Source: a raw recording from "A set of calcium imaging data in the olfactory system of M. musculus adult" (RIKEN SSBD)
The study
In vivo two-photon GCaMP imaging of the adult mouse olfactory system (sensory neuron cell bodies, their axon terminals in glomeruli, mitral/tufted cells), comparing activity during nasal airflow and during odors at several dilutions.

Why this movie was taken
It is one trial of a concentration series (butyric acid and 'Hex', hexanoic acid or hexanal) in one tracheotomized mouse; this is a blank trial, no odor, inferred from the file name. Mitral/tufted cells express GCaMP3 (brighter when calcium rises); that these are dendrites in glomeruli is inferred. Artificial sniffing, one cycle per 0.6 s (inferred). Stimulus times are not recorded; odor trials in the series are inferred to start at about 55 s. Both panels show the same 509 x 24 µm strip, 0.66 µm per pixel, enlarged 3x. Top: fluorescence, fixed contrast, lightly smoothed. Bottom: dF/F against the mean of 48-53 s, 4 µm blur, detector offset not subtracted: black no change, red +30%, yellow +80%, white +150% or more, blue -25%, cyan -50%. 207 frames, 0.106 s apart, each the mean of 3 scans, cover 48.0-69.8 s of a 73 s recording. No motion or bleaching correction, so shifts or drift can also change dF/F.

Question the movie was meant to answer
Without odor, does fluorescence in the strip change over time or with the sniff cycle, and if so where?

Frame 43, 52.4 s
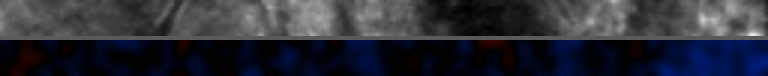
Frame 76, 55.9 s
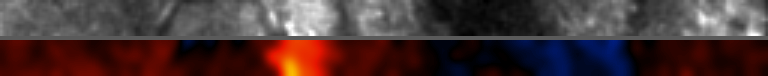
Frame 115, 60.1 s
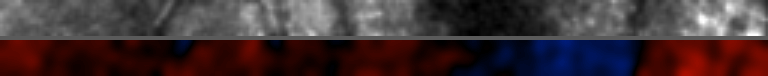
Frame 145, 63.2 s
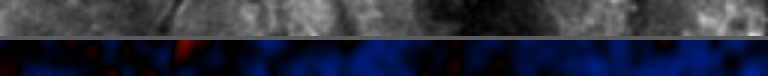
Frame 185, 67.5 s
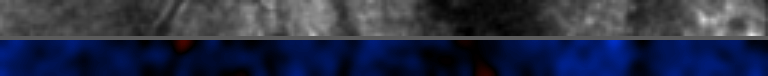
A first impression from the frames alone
A nominally odorless trial evokes a patterned six-second response in several glomeruli. From about 55.1 s the bright tuft is excited (to about 53%) and adapts, the brightest end enlarges its sniff ripple, and the tuft past the gap is suppressed. The episode stops near 61 s, matching the inferred odor window. Nothing similar occurs in the seven seconds before. A square time course with mixed signs looks like a stimulus, perhaps a valve pressure step, carrier flow or trace odor. If it is mechanical, glomeruli carry a selective flow-step response that would be embedded in every odor response of the series. That the trial is a blank is inferred from the file name, so a mislabelled or contaminated trial must come first.

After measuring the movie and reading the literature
"Blank" trial evokes a timed response in glomeruli
In one mouse recording labeled as having no odor, five of seven measured olfactory-bulb regions became brighter or dimmer in the same six seconds when odor acts in four other trials, so something in the stimulus protocol reached the animal, but whether it was a faint vapor or the valve's air change remains untested.

What made the bulb respond in a trial labeled blank cannot be tested here: there is no log, vapor or pressure trace, and no second blank. What can be shown is that it responded. In this one trial 5 of 7 regions changed. The bright tuft and an arc on its left border rose (peaks 51% and 90%) and adapted; the next tuft rose briefly by 14%; the bright end gained 14% with a modestly larger sniff ripple; the tuft past the dark gap sank gradually to about -24% and lost much of its ripple. Before 54.7 s no 2.4-s mean exceeded 4.2% in any region of any of the five movies. Motion, splices, clipping and scan averaging do not explain it.

The first crossing, 55.08 s, matches 54.87-55.08 s in 4 of 4 odor trials, and suppression half-recovers at 61.42 s against 61.53-61.74 s in the three odor trials that suppress the same tuft. Some parts do not fit a square step: the bright end falls early (60.58 s), and most regions begin after the arc. Locking to the stimulus protocol is nevertheless the safest conclusion.

Vapor or flow? For vapor: tuft and arc adapt as in odor trials, the bright end builds over several sniffs as in Hex, and neither the sniff rate nor the left glomerulus's airflow ripple changes. Against: the pattern is not a scaled copy of either series odor. The left glomerulus, +280 to +340% in 4 of 4 odor trials, gives +5%, and the next tuft goes the opposite way early in 4 of 4. The phase test I added also counts against me. In the blank, sniff phase stays within 0.02 s in all seven regions, whereas in odor trials the left glomerulus shifts by 0.13-0.33 s. That resembles a gain change of the existing airflow rhythm, though the bright end in both Hex trials also grows without shifting. I therefore lower a weak, different vapor (solvent, vial or tubing residue, mislabelled trial) to about 58% and raise a flow step to about 32%.

The first reader's further claim, a flow response embedded in every odor response, is not shown: shared suppression appears in only 3 of 4 odor trials.

The probable source paper, Iwata et al. 2017, could not be read. The nearest paper opened, PMC6597857, reports clean-air excitation and suppression and blames incomplete clearance for small transients; blank and solvent controls are standard. What remains is one blank with a response in the odor window, which should not serve as a zero-stimulus baseline.

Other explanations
1. Valve, pressure or carrier-flow change sensed mechanically, about 32% (raised after). For: exact timing; unchanged sniff phase in 7 of 7 regions; near-silent left glomerulus, which argues against trace series odor; one tuft suppressed in the blank and in 3 of 4 odor trials. Against: left glomerulus's airflow ripple unchanged (8.0 to 7.3%); build-up over 4 to 11 sniffs; nasal flow probably set by the pump (inference).

2. Simple carry-over of Hex or Bua: least favored form within the 58%. Against: left glomerulus. File numbers, if chronological, place this blank before the odor trials opened (26-31); trials before 23 are unknown.

3. Cue or top-down input such as a valve click, about 4%: not excluded.

4. Spontaneous fluctuation, about 4%. Against: onset within about 0.2 s of the odor onsets, recovery of suppression within about 0.3 s, nothing alike before or after.

5. Motion, focus, bleaching or display artefact, about 2%. Against: checks. A small edge signal at the vessel near x 180 may be movement or vessel change.

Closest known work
NEAREST OPENED: PMC6597857 (passages). Artificial inhalation; 9.5% of superficial tufted cells and 0 of 89 mitral cells respond to clean air; some are suppressed by clean air; small transients after odor are attributed to incomplete clearance. Same: mixed-sign responses without intended odor, and residue as a cause. Differs: locked to inhalation, single cells. Left as new: only that in one nominal blank a mixed-sign response is locked to the odor window.

PMC13116878 (passages): reviews airflow responses in about 50% of glomeruli (citing Carey 2009, Iwata 2017); its own clean-air switch did not significantly change basal ratios. Differs: slow basal map.

PMC9352350 (passages): includes blank and solvent controls and washing against inter-trial contamination; most odorants act at picomolar to nanomolar levels. Differs: sensory input.

PMC3027679 (passages): nasal flow itself changes spontaneous mitral/tufted activity in rats. Differs: imposed nasal flow, not valve switching.

PMC11908152 (passages): mitral/tufted glomeruli excited or suppressed depending on concentration. Differs: no blank response in the passages seen.

PMC3578271 (passages): ON, OFF and INHIBITED juxtaglomerular responses. Differs: no blank episode in the passages seen.

PMC8691435 (abstract only): clean-air pulses evoke patterned glomerular activity in honey bee.

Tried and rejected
- Blank as a scaled copy of Hex or Bua: early profile r -0.07 to 0.10. Without the left glomerulus, early r is 0.68, 0.68, 0.51, 0.13 and late r 0.78, 0.82, 0.81, -0.41: some likeness to three trials, none to Bua 1:900.
- Motion, splices, clipping: rejected. In odor trials up to 8% of bright-tuft pixels clip, so odor amplitudes there are slightly underestimated.
- Change of sniff rate in the blank: none (1.677 vs 1.674 Hz).
- Sniff phase as a test of vapor against flow: ran against the vapor reading, not decisive.
- Pre-window sniff phases agree across trials within about 0.15 s, so sniffing looks time-locked to the recording.
- A check of the bottom panel's colors was cut off in the output and is not used. A check failed on a syntax error; a check found no search quota left.

